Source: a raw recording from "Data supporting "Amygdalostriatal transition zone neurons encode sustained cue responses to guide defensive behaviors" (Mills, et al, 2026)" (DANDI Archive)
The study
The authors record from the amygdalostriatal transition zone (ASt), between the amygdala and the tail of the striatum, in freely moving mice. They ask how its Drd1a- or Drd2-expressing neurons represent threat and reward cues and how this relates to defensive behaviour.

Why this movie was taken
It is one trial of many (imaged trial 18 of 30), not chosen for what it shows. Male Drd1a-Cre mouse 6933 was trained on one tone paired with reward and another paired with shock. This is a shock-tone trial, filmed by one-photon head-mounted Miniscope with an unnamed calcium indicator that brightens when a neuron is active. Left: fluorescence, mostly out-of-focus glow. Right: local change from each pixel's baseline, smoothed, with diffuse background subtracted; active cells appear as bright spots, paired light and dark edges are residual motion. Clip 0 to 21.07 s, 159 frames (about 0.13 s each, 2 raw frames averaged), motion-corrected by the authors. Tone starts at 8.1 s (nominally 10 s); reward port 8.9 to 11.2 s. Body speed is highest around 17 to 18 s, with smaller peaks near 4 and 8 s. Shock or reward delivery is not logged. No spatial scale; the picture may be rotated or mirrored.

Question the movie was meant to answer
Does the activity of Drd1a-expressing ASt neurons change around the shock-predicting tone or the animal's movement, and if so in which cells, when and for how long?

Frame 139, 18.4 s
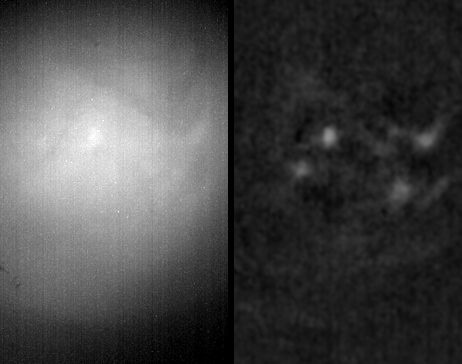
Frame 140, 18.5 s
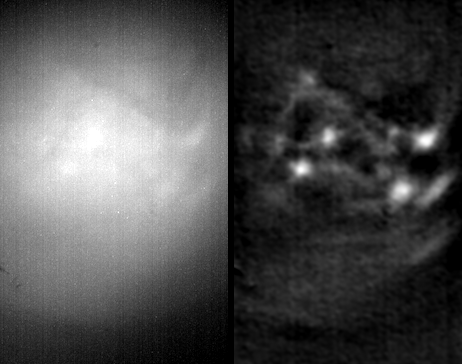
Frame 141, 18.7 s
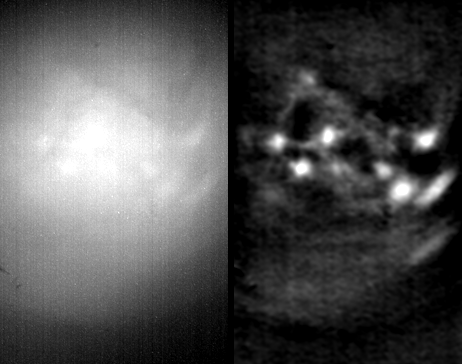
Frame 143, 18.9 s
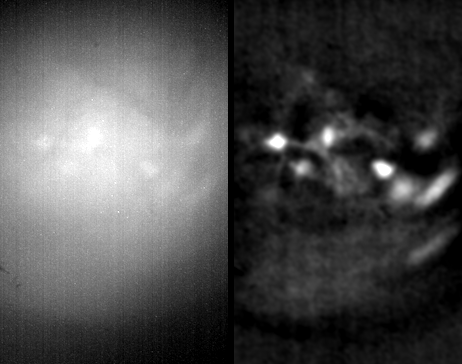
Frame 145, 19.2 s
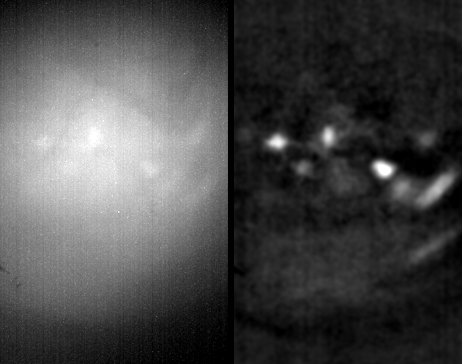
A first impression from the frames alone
One shared drive near 18.5 s recruits an early, brief group and a later, sustained group of Drd1a neurons, without a travelling wave. Seen: the late marginal cell and both round cells are faint at 18.4 s, strong at 18.5 s and clearly fading by 18.9 s. The mid-field cell and the cell beyond the hollow become compact only at 18.7 s and are still raised at 21.1 s. The late mid-field cell lies between early cells, so neither a spreading front nor a one-sided focus sweep orders the onsets simply. Established: calcium outlasts spikes, so a flat raw plateau of about 1.7 s needs continued calcium entry or very slow clearance. Inference: the early group may signal the event (shock or tone end) and the late group the aftermath, for example the defensive state, by different inputs or D1-dependent persistence. One unlogged trial cannot decide.

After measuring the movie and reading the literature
Shock-time burst with two delayed, longer-lasting cells
When the shock was due, a field of mouse brain cells lit up almost together; most faded within a second or so, but two came on about a tenth of a second later and stayed brighter for the rest of the clip, in a single trial.

The deciding test could not be run: whether the same cells keep their timing over this mouse's other shock trials. What follows is one trial.

Among seven responding spots measurable without heavy clipping, two come on late, and the same two are the only ones still above a quarter of peak at the end; none of the four early spots is. The cells beyond the hollow and in mid-field show at most 0.14 of peak at frame 140, when the late marginal cell and the second round cell are at 80-100%. The lag is one displayed frame, about 0.13 s. Early cells decay in about half a second; the late ones with time constants of 1.85 and 5.7 s, the latter extrapolated beyond the clip.

Several results go against the reader. The 'flat plateau' is a display ceiling; the mid-field trace falls steadily. The two late cells differ threefold in decay, the marginal streak is intermediate, and a third late spot, in a clipped area, is not sustained. No planar wave is detected, but the test is weak. One result went against me: my first test found no link between onset and persistence, but five of its twelve spots were clipped. Without them the link is strong (rho -0.86, n=7, p=0.012), though the cut was chosen afterwards and the strictest cut gives p=0.066.

Processing cannot easily make the split. In-plane motion predicts at most 0.54 units against 7.5-12.7; three annuli agree. The change panel's smoothing and ceiling do create the faint 18.4 s onset and the plateau. Pairing raw frames limits the lag's precision, and the clip's end hides the full decay. Focus shift was not modelled.

The event is probably the shock. In training the shock ends with the tone, which lasts 10 s in imaging sessions. The largest brightening falls within 0.12 s before tone + 10 s in three of three other paired mice and zero of two unpaired ones, which show only small rises there. The fastest running changed the field little. Against this, the burst here is at tone + 10.44 s, running precedes it, the glow scales with baseline brightness, and a second field-wide jump at 12.3 s has no shock.

Cause is untested. The mid-field cell was already slow earlier (1.95 s) but slower here, so continued calcium entry in that cell is likely. The late cells have the largest peaks, against weak drive as the cause of the lag. Separate inputs, aftermath coding and D1-dependent persistence have no evidence.

The nearest paper opened outside the source reports footshock and movement responses in neighbouring D1R+ tail-striatum neurons; the source reports shock-responsive Drd1a+ subsets. What is left is a lag and slow decay in two cells.

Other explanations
(a) Motion, focus or illumination explains the whole burst: about 8%. For: gain-like glow, 0.55 px shift, the 12.27 s flash, and K035's short movement-like jump. Against: spots at least 14 times larger than the shift predicts; cell-specific decays; texture recovers to 0.985. It may contribute to the diffuse part. An axial (focus) shift was not modelled.
(b) Movement or escape rather than shock: about 15-20%. For: high speed precedes the burst; D1R+ ventral tail-striatum cells respond to movement onset (PMC9897731). Against: the field mean varied by only 2.5 units during the fastest running and by 1.3-2.9 around the earlier speed peaks. Depends on the file's clock being right.
(c) Tone offset: about 5-8%. Unpaired mice show only small rises there, but those rises are in the top 2-4% of their frames.
(d) Persistence is display or neuropil: about 5%. Clipping explains the flat top only; slow decay survives three annuli and high-pass contrast.
(e) Duration is indicator load, saturation or event size: about 35% for mid-field. For: it was slow earlier; the two late cells have the largest peaks of all spots (13.8, 11.3). Against: marginal cell (9.8) and round 190,168 (8.9) decay in about 0.5 s; jGCaMP7f slows only about 1.5-fold after ten spikes (PMC12045362, slice boutons).
(f) Lag is weak drive reaching threshold later, not a separate input: about 30%. Against: the late cells have the largest peaks. For: no measurement separates a single input with different cell latencies from two inputs.

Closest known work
Nearest opened paper outside the source: PMC9897731 (opened, passages; ventral tail striatum, Drd1a-Cre, GCaMP6m miniscope): 45 of 163 D1R+ neurons respond to a 1 s footshock, and subpopulations respond to movement onset. Same cell type, method and neighbouring region; longer shock, slower indicator; the passages read do not sort responders by latency or duration. What is left as new: a one-frame lag and slower decay in 2 cells of one trial.
PMC13592531 (opened, passages): same data; shock-responsive Drd1a+ subsets and heterogeneity reported; no latency/duration classes at the shock in what I read.
PMC12045362 (opened, passages): jGCaMP7f decay slows about 1.5-fold after 10 spikes, in slice boutons, not somata in vivo.
PMC10060165 (opened, passages): jGCaMP7f half-decay 277 ms in one in vivo preparation, near the early cells.
PMC12273993 (search listing only, not opened): transient and sustained dmPFC neurons in threat-memory retrieval; cue-linked, cortex.
PMC12309445, PMC10730531 (search listing only, not opened): other regions, leads only.

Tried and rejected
Flat raw plateau of 1.7 s: rejected, clipping of the change panel.
Two-frame lag: rejected, onset lag is one frame.
My own claim of no latency-persistence relation: withdrawn, it rested on 5 clipped spots of 12.
My own claim that all 12 spots were unclipped: wrong, corrected.
My own claim that unpaired mice show nothing near tone end: narrowed to small rises, not their largest.
Planar front: not detected, p=0.28, weak power and clipped spots included.
In-plane motion making the spots: rejected.
Neuropil subtraction making the lag: rejected with three annuli.
Central bright cell: unusable, clipped; its dip is false.
The same split in other mice: not measurable.
Not runnable: other trials of this mouse, raw 15 Hz frames, logged shock times, shock omission.

